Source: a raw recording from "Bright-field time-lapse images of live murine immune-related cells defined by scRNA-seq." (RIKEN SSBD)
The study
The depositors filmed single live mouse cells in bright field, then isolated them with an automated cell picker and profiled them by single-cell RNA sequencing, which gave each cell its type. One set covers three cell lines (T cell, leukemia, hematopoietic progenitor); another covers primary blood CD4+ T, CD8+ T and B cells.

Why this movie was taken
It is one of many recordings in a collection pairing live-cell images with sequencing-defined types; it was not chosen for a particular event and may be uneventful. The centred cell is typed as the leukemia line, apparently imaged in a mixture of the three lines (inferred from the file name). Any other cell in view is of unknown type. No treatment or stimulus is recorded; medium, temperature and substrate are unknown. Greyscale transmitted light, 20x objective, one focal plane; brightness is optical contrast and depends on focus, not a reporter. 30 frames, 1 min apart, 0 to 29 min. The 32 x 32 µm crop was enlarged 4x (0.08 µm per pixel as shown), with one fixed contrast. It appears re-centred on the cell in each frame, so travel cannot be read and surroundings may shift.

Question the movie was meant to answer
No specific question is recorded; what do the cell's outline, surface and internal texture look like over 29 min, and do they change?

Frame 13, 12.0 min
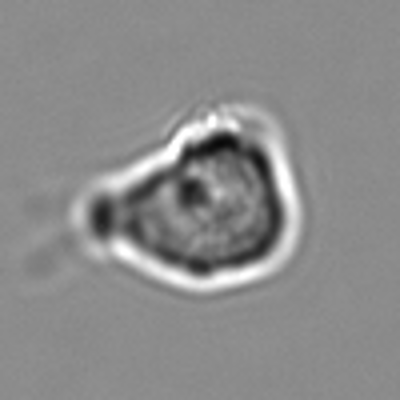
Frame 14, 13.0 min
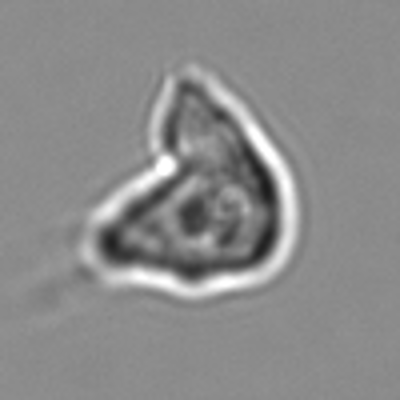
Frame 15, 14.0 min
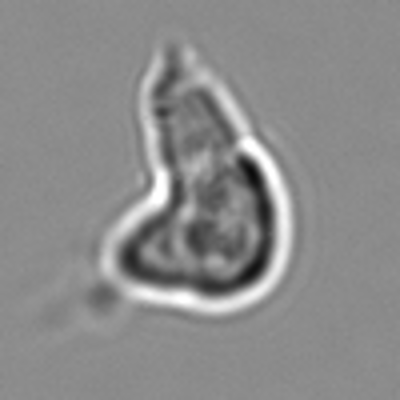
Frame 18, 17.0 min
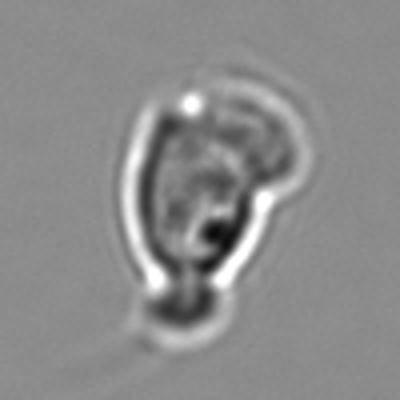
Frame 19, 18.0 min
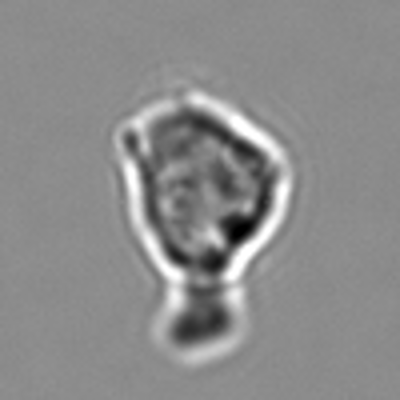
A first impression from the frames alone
Front-base constriction may become the next rear neck as the body squeezes through it. Frames: at 15 min the neck is at the front base (about 5 µm) with the dense spot behind it. At 16 min it is open to about 7 µm. At 17 min a neck sits at the rear, with the dense spot just ahead of it and a knob behind. The same order fits 2 to 3 min (waist and dense material behind it, then rear neck with dense material ahead) and 7 to 8 min (flank cleft, then main tail constriction with the cluster just ahead). Established: constriction rings that stay in place while the body passes through are a classical description of moving lymphocytes, and tailed 'hand-mirror' forms are known for leukemic lymphoid cells. Inference: the rear knob may be the last part of the body left behind a ring, not a separately built uropod, and the dense cluster would report passage through it. The wide neck at 16 min and the rear appendages already present at 2 and 7 min leave independent rings possible.

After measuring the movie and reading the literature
Rear neck appears away from the front waist
In one mouse leukemia cell mapped back onto its dish, the neck that appeared at the back lay about 5 to 7 µm from the earlier front waist in 2 of 3 episodes and near it in 1 of 3, so the idea that the cell squeezes through one fixed ring is not supported for the main episode; how the neck forms was not tested.

Limits first: this is one cell with three episodes, sampled each minute without labels. The tests that would settle mechanism (fast imaging, nucleus, myosin, adhesion) cannot be run here. The position test was run in one movie.

A lymphoid cell can look pinched because its body squeezes through a ring that stays put, because a constriction travels rearward, or because a lagging rear necks off locally. The first reader favoured the first. The main shapes are real: a 5.1 µm front-base waist at 15 min, a wider base at 16 min, and a 5.1 µm rear neck with a knob at 17 min. The comparison episodes fit less well: at 3 min no neck minimum is measurable, and the 7 min cleft is one-sided.

Because the crop follows the cell, I registered its faint fixed background to recover positions. Each step gave a leading peak, 76 of 80 multi-frame closures agreed within 1 pixel, and an immobile cell gave 0-1 pixel. The decisive step is the weakest, and three of the four failed closures span it; its four half-images nevertheless agree within 1 pixel, the left half narrowly. The pattern may lie on the dish or in the optics; the latter needs an accurate stage return.

In 2 of 3 episodes the rear neck is displaced from the earlier waist, by 7.1 and 5.3 µm. In the third, cleft and tail root coincide within about 1-2 µm, which fits a shared site. In the two comparison episodes the tail already existed, so only the main one tests neck formation. There, the level of the future neck was still about 10 µm wide one minute earlier, and a corner persists near the old waist, but on the right flank only. The dark spot, if a single object, has not reached the old waist level.

A fixed ring is therefore not supported for the main episode. A lagging rear that necks off locally fits best: the knob appears about 2.5 µm from an earlier rear appendage, and faint fibres trail there. Against it, no rear appendage is scored in frames 16-17, and the tail shifts by several µm at other times, so it is not anchored throughout. A constriction travelling at 3.5 µm/min remains a serious rival.

None of five other movies clearly repeats the order by eye; one leukemia case is ambiguous. The record is silent. The nearest paper opened describes lagging rears and trailing fibres in infected neutrophils; rearward contraction waves are known in fly cells. What is left is a position comparison in one cell: a modest, mostly negative result.

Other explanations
1) One constriction that travels rearward relative to the dish: about 22%. For: waist and neck have equal widths (5.1 µm); 7.1 µm in 2 min needs only 3.5 µm/min; 1 min sampling cannot exclude it. Against: no intermediate waist in frame 17, and frame 18 has a right-flank corner together with the rear neck.
2) A ring fixed on the substrate with the body passing through (first reader): about 8%. For: order of shapes; the 7-8 min cleft coincides with the tail root within about 1-2 µm. Against: 7.1 and 5.3 µm mismatches in 2 of 3 episodes; the spot has not passed the old waist level; in the two comparison episodes the tail already existed.
3) Focus or halo effect: about 5%. For: single focal plane, blurred knobs, faint front halo in frame 17. Against: two-sided necks measured in frames 18 and 19.
4) Registration error at 17->18: about 3%. For: the weakest step, and long gaps across it fail. Against: four half-image fits agree within 1 px, and 16->18 gives (15,11).
The dark spot may not be one object: it goes from 59 to 26 grey levels between frames 17 and 18.

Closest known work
Nearest opened: PMC9630475, infected human neutrophils with a uropod retraction defect, elongated rears and trailing fibres. Same: a rear that lags and trailing fibres. Differs: infected or drugged neutrophils, chemotaxis, persistent defect; waist and neck positions were not compared in the passages read. Left as new: only the position comparison in one leukemia cell.
PMC8058417 (opened): VLA-4 adhesiveness is raised at the rear of effector T cells, LFA-1 at the front. Same: a possible basis for a held rear. Differs: coated substrates; it also says uropods are often detached on ICAM-1, which speaks against assuming adhesion here.
PMC12148041 (opened): rearward actomyosin waves in swimming Drosophila fat body cells. Same: resembles rival 1. Differs: in vivo, other cell.
PMC9614430 (opened): review citing a contractile ring moving relative to the fat body cell.
PMC13503823 (opened): endo-lysosomes gather at the T-cell uropod, one possible identity for the dark spot.
PMC3757496, PMC3619129 (not opened, abstracts): T-cell uropod formation.
The classical stationary ring papers on lymphocytes were not retrieved; known from memory only.

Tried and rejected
Tests the claim needs that could not be run: fast imaging of waist to neck, nuclear and myosin labels, adhesion marker, inhibitors. Not run: the neck position test in other movies, and tracking of the fibres.
Rejected: crop coordinates alone (the crop moves 4.8 µm up and 3.2 µm left between frames 17 and 18); whole-outline segmentation as a width measure (loses thin lamella); five-frame registration (4 of 25 failed); gain-boosted views (saturated); dark-spot passage as proof (identity uncertain); a tail anchored to one patch for the whole movie (it shifts several µm).
Processing: enlargement is bicubic with no averaging or dropped frames, so neither should create a 5-7 µm separation. The moving crop could and was corrected. One-minute sampling and a single focal plane could hide a travelling constriction.

